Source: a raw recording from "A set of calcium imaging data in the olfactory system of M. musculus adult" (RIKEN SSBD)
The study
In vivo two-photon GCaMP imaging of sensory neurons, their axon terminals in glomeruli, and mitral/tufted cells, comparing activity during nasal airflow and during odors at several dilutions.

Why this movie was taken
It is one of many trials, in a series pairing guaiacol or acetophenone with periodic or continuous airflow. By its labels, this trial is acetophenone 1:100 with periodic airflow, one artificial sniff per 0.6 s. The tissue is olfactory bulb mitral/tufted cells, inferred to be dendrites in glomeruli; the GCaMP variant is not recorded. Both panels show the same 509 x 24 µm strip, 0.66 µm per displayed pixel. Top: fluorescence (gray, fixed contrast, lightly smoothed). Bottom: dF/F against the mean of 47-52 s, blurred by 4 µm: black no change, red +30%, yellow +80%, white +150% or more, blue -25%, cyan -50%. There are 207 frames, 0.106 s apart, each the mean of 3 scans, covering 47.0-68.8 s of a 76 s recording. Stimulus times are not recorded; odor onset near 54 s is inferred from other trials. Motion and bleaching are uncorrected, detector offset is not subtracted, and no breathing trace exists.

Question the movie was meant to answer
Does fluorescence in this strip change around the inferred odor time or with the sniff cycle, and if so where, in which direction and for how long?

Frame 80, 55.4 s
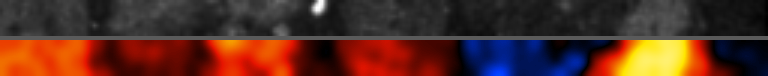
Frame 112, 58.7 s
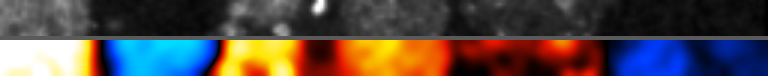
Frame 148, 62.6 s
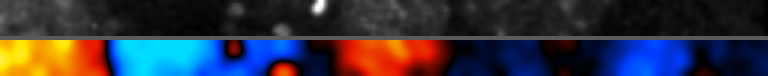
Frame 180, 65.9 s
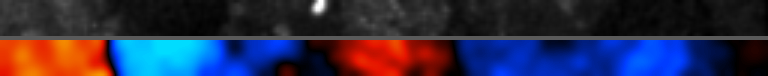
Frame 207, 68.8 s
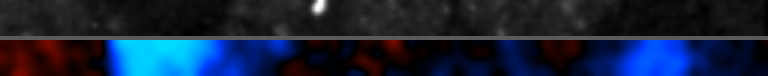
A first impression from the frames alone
After the odor response collapses, two glomeruli follow each sniff much more strongly than before odor and now lead the second domain. Seen: near-end tufts swung only about 8% either way before odor, but from 61.9 s they peak at 45-85% on each sniff, growing to about 63.1 s and then waning. The unit beyond the body reaches about 50-60%. Both now lead the second domain by 0.1-0.2 s, although they trailed it before odor. Inference: residual acetophenone carried in by each air pulse is likeliest. Because the phase moved, a plain gain increase of the earlier airflow response fits less well; an odor-induced change in receptor or circuit sensitivity to airflow remains possible.

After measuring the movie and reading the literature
After-odor sniff rhythm, stronger and half-cycle shifted
About one second after a strong acetophenone stimulus ends, two of six regions measured in a strip of mouse olfactory bulb pulse with each artificial sniff about four times more strongly than before the odor and at a very different point of the cycle, in both trials tested; whether the air was odor-free by then was not measured, so leftover odor may explain it.

The test that would decide the cause, odor concentration at the nostril after offset, cannot be run. What can be counted is clear.

Before odor, every region follows the artificial sniff with its own phase. The near-end tufts (A) and the unit beyond the compact body (D) swing by about 8 and 7% and peak 0.12-0.17 s after the second domain (E). Acetophenone drives A and D strongly. When that response collapses near 60.9 s, both fall quiet for almost a second, although E still peaks at 61.4 and 62.0 s, so air was still pulsed. They then return abruptly with sniff amplitudes of 30 and 28%. In both acetophenone-periodic trials, 11 of 11 post-odor cycles in A and in D exceed twice the largest pre-odor cycle, and 0 of 11 do in B, C, E or F. Peaks precede E in 11 of 11 cycles (12 of 12 in trial 36), against 0 of 11 before. Because the cycle is 0.6 s, a lead of 0.17 s could equally be a long lag. Neither guaiacol trial shows the effect. Motion, averaging and display do not explain it.

Some measurements narrow the claim. C is strongly driven by acetophenone yet has no after-rhythm, so this is not a property of all odor-excited regions. A region at the far edge has the late phase before odor, so that phase is not created by odor. D does not wane by 66 s.

The first reader was right that a plain gain increase fails. Residual acetophenone remains likeliest (about 0.5): the effect is limited to acetophenone-driven regions and fades in A. Against it are the silent second, the growth of D, the drift to earlier phase, and the continuous-airflow trial, where D stays suppressed near -24% with no step before both climb slowly. Odor desorbing into still nasal air, or rebound cut by sniff-timed inhibition (about 0.3), would fit that trial better; both are untested.

The probable source, Iwata and colleagues 2017, could not be read; its Figs 8 and S8 may show these traces. The nearest paper opened, PMC7378796, describes sniff locking and phase advance during odor. Post-odor 'afterimages' are known by title. I found no report of a region-specific, strongly phase-shifted rhythm after odor, but searched only open abstracts and passages. Two trials in one apparent strip, no stimulus times, and odor confounded with concentration limit the conclusion to these two regions.

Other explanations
1. Circuit after-effect or rebound cut by sniff-locked inhibition, about 0.3. For: silent interval; slow rise of A, D and B in 34; timing close to antiphase; growth of D. Against: abrupt burst rather than ramp; B rebounds in 34 but stays near -44% in 35 and 36; time above mid-range only 38-43%; inhibition not measured.
2. Changed odor- or flow-sensitivity of receptor neurons, about 0.1. Not separable from 1: only postsynaptic cells (inferred) are imaged.
3. Plain gain increase of the earlier airflow response, under 0.05: contradicted by a 0.36-0.40 s phase change while E moved 0.05 s.
4. Changed airflow for all units, about 0.03: E keeps amplitude, period and nearly its phase; guaiacol trials slip by 0.03 s too. A valve-related change reaching only part of the epithelium is not excluded.
5. Motion, bleaching, display, averaging or excerpting, under 0.02. Bright body amplitude is 0.9-1.1% post-odor. The 3-scan averaging acts on all units alike and blunts rather than creates a 0.6-s rhythm; odd and even frames alone give the same amplitudes and phases. The excerpt ends at 68.8 s, so the end of the effect is unseen. The 47-52 s baseline scales amplitudes equally before and after. No duplicate frames, 0.03% saturation.
6. Free-running oscillation or natural breathing, under 0.05: same phase relative to E in both trials, though A and D's period is reproducibly about 1% shorter.

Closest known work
Nearest paper opened: PMC7378796 (passages). Same: sniff-locked GCaMP activity in mouse bulb and odor-evoked phase advance in mitral cells. Differs: phase change occurs during odor. Left as possibly new: a stronger, strongly phase-shifted rhythm after odor in some regions only.
PMC3610170 (passages): M/T GCaMP2 imaging; apparent offset responses can come from sniff bursts in awake mice. Here sniffing is fixed and the rhythm lasts seconds.
PMC4672005 (passages): M/T latency and amplitude vary with concentration and adaptation; no post-odor case in passages read. Its bibliography lists a PNAS 2013 paper on bulbar representations that 'persist as an odor afterimage' (PMC3761593; not available), probably the closest known kind of result; title only.
PMC6397952 (opened; abstract): M/T cells signal concentration decrements across sniffs; not seconds of phase-shifted rhythm.
PMC6325545 and PMC8127944 (passages): nothing on this. PMC9008203: one passage on orthonasal and retronasal flow. PMC3626767 and PMC4208450 (retronasal input): search listing only, a check.

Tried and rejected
Motion; duplicates and saturation; off-frequency noise floor (0.3-1.8% for A and D); global airflow change (E, guaiacol trials); independent clock (free-period fits); frame-subsampling artefact. Line odor tested against the continuous trial: no early tonic excitation. Phase-folded cycle shape and rise, fall and time above mid-range only weakly separate excitation from rebound. Scattered light: B's 1.3% residue shares A and D's phase and may be spill; F's is about 0.1 s later. Not run, because the data do not exist: odor concentration at the nostril, sniff trigger, receptor-axon imaging, guaiacol at 1:100, acetophenone at lower dilution.

